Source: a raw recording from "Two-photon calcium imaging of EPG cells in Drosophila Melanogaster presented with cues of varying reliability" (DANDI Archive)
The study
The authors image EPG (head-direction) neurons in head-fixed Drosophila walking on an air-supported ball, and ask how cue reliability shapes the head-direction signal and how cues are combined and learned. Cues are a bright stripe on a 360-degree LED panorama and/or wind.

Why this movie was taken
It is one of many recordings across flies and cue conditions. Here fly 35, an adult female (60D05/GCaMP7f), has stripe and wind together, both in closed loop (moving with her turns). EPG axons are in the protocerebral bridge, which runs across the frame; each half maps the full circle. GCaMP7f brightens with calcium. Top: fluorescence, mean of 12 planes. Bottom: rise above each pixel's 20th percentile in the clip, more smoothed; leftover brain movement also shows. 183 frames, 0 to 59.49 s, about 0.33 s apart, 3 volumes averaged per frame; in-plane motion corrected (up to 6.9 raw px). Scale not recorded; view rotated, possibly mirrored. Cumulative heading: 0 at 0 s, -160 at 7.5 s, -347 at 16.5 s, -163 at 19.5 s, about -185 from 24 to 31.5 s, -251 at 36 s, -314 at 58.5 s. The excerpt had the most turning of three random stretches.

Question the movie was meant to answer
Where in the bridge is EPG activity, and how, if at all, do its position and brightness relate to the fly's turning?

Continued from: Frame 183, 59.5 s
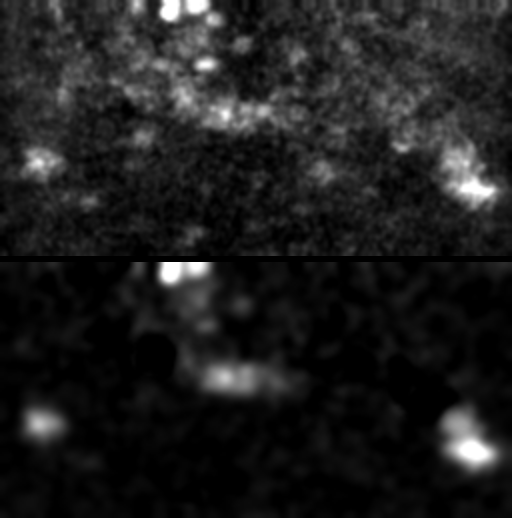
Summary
EPG neurons carry heading as one activity bump that the bridge reads out twice. Recurrent excitation and broad inhibition are known to sustain such a bump, while turn-driven PEN inputs shift it and visual and wind inputs anchor it. At 0 s GCaMP7f activity straddled the map's seam, at the outer ends and midline. It moved the same way along both halves in holds and jumps, trailing the fly's negative turn by some 40-70 degrees, and caught up at the seam at 15.7 s, near a full turn. It reversed at 17.0 s and swept back at 19.3 s, now close to her heading. When she stopped turning it dimmed and slid about one glomerulus past her heading, where it stayed from 24.5 to 32.5 s. It brightened and moved back at 33 s as turning resumed, dimmed again around 37 s, jumped in the positive direction at 41.2 s, and dimmed and slid back from 43.5 s while she was almost still. From 48 to 57 s it swung and jumped with her alternating turns, and by 59.2 s it had reached the seam region. The final frame favours the opposite pair of seam patches from the first, so the bump stopped just short of the seam.

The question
EPG activity forms matching peaks in the two halves, and their shifts follow turning. With about half a second allowed for delay, the bump moved in her direction in 20 of the 22 1.5 s intervals in which she turned at least 14 degrees. Absolute position is looser: it matched her heading near -347, -163 and, at the end, -314, but lagged on the first circuit (about 90-110 degrees at heading -160) and stayed 40-75 degrees short of it at most samples from 49 s. Brightness is also related to turning. Across 39 intervals, more turning went with a stronger bump (rank correlation about 0.7, against at most 0.5 for 33 time-shifted comparisons), and peaks were about 1.5 times higher when she turned 30 degrees or more than when she turned 9 or less. The bump was dimmest in the three still stretches (24-32.5, 36-38 and 44-46.5 s). Exceptions are a bright bump with little turning at 6-7.5 s and for about a second after 42 s. The link was similar in a stripe-only recording of this fly and in one other fly, and weaker in a third. Forward walking is not reported, so turning cannot be separated from locomotion or arousal. With both cues following her turns, their contributions cannot be resolved.

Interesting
1. The bump halves in strength within a few seconds of stopping and recovers in under a second. It does so in overlapping glomeruli, so identity alone cannot explain it, and some off-bridge spots barely change. In other flies EPG amplitude rises with turning speed and falls when PEN output is blocked [PMC5440168], so lost PEN drive is a good candidate; arousal or forward walking could contribute. Test: record forward speed, and silence PEN neurons at walking onset and offset.

2. In all three still stretches the bump slid in the negative direction and came to rest in nearly the same glomeruli. Twice this brought it into line with her heading, as cue anchoring would, but from 24 s it carried it away, which suggests internal drift or a favoured resting position. I am fairly sure of the slides, not the cause. Test: longer still periods at many headings, with cues on and off.

3. The bump often lags a turn and then catches up in one step of a glomerulus or more, as at 15.0-15.7 s and 59.2 s. This could be late cue correction, unsampled turns or a network that moves stepwise. Test: align unaveraged volumes with continuous ball rotation, in darkness and after cue jumps.

4. The paired spots above the bridge brighten with seam activity and fade over seconds after 19 s, more slowly than the axons. They may be seam-tuned EPG cell bodies; identity is uncertain. Test: trace their neurites while imaging soma and axon together.

